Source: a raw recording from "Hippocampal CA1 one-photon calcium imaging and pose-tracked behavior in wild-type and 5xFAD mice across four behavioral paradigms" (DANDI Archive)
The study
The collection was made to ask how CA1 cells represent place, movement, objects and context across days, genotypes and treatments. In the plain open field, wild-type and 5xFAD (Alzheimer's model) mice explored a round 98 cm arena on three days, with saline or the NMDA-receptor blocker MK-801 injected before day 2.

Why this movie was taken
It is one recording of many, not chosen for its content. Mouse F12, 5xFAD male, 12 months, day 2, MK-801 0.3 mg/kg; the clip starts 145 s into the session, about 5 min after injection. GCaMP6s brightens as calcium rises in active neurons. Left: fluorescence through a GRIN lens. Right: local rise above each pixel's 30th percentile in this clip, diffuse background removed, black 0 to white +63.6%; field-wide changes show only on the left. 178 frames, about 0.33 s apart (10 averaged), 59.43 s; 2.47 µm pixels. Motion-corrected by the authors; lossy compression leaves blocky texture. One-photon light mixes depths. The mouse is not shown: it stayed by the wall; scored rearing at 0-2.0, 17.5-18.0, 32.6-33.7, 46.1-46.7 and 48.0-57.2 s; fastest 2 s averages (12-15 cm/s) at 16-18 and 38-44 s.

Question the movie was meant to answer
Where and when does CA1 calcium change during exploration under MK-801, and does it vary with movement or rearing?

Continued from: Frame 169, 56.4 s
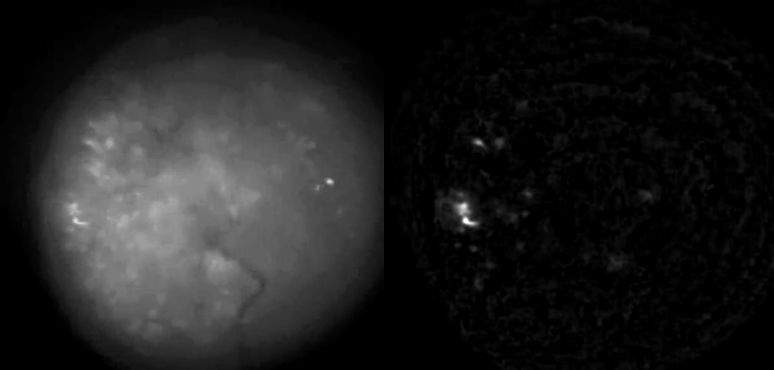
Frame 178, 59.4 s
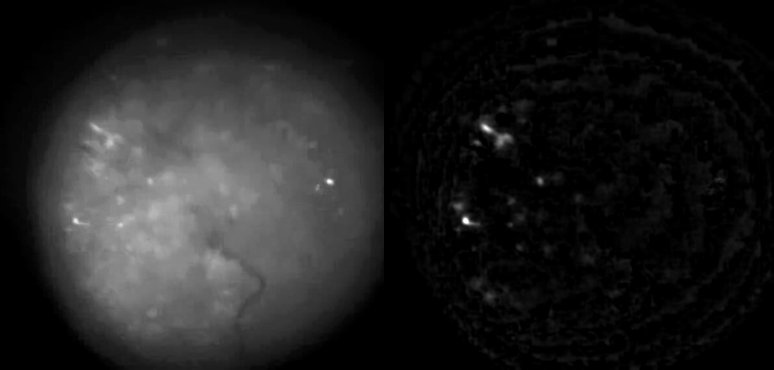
CA1 hands its activity to new cells as the rear ends and field-wide glow recovers, but one return to the ground cannot show whether a fixed group marks it. By 57.1 s, around the end of rearing, a round cell low in the cluster and another at its upper inner border flare; both had begun to rise at 56.7 s, before the rear was over, and fade over one to two seconds, as after brief bursts. An upper cell strengthens with branches below. The branches peak up to 0.7 s after the body, yet most have gone by about 59 s while the body keeps over a third of its rise. Earlier loss would fit a dendrite; the late peak leaves a neighbour's process possible.

The lower outer-margin cell dips, then recovers with its inward tail by 57.4 s, probably through renewed spiking. The glow around its pair falls in step with the upper member, so it was probably light spread from that cell. A solitary inner cell flares by 58.1-58.4 s, and an upper pair follows by 59.1 s.

Across this clip, CA1 under MK-801 keeps rotating active cells. Glow across the field is high when the mouse runs and lowest in the long, nearly stationary rear, while individual bursts require neither running nor rearing. Without a matched saline session, the drug's effect remains unknown.

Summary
CA1 neurons fire when hippocampal and entorhinal input overcomes local inhibition. Spikes admit calcium, and GCaMP6s reports it with a lag of a second or more. Two signals appear here. Local bursts of about one to several seconds pass among changing cells, mostly within one cluster at the edge of the field, although focus and expression may limit what is visible elsewhere. Beneath them, a diffuse glow rises and falls across the whole field.

Lulls near 8.4, 23.8 and 53.4 s separate staggered recruitments. The glow jumps about 11% at 15.1-15.8 s, stays high while the mouse moves, and drops about 12% at 21.8-22.5 s as it stops. A burst of cells at 25-26 s comes while it barely moves. Recruitment and glow peak at 32 s, before a rear, and collapse during it. Different groups turn over through the 38-44 s run. The glow is lowest at 53.4 s, within the long rear, while a few cells still ignite.

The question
The movie answers partly. Local calcium rises are mainly in the edge cluster, with a few toward the centre and one isolated source opposite (0.0, 17.5, 30.2, 44.0 s).

Activity does vary with movement. Over thirty 2 s averages, field-wide glow follows speed closely (r = 0.85; none of 29 time-shifted versions matches it), and the area of local rises does so less tightly (r = 0.67). New rises are about two to three times as frequent around the runs (15.4-22 and 38-44 s) as in the long rear. The same mouse on day 3 shows the glow relation (r = 0.85) and a saline wild-type clip a weaker one (0.69), but two other 5xFAD mice on MK-801 do not show it clearly (0.43, -0.10). It is therefore neither unique to MK-801 nor universal.

Rearing has no single effect: recruitment precedes two rears (31-32, 47.7 s) and falls during them, but the long rear is also nearly stationary, and cells still ignite in it (49.4-56.1 s). Arcs at the lens margin follow field brightness, not displacement; leftover sideways shift is at most about 1.6 µm. Focus and blood-flow changes are not excluded. MK-801's effect cannot be judged without a matched saline session, or place tuning without position. In wild-type mice, 0.2 mg/kg dimmed CA1 signals and raised correlations between cells [PMC11592077].

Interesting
1. The streak-bearing body, the compact cell below it and a small lower outer-margin cell fire together near 21.8, 26.2 and 38.6-38.9 s. Their pairwise correlations (0.62-0.80) exceed every time-shifted control, and the compact and margin cells lie about 135 µm apart, so they are unlikely to be one cell. Shared input is probable, with moderate confidence. Longer recordings should test whether the grouping persists after the shared glow is removed; two-photon imaging would check crosstalk.

2. Thin processes often fade before bodies (1.7, 13.4, 41.5, 51.0 s), which could reflect faster dendritic calcium clearance. Continued spiking in the body would look the same, and at 37-38 s body and process fade almost together. Confidence is moderate that the lag is real but low that it is dendritic. Sparse labelling with two-photon imaging would match each process to its soma.

3. The isolated source keeps strong standing fluorescence while its local rise comes and goes, in bouts near 0-5, 17-29 and 42-49 s; the last two begin around fast runs. It may be a high-expressing or calcium-loaded neuron. Plaques in another amyloid model are surrounded by hyperactivity [PMC5114608], but that link is only a guess here. Follow it across days, then stain plaques and GCaMP afterwards, with wild-type controls.

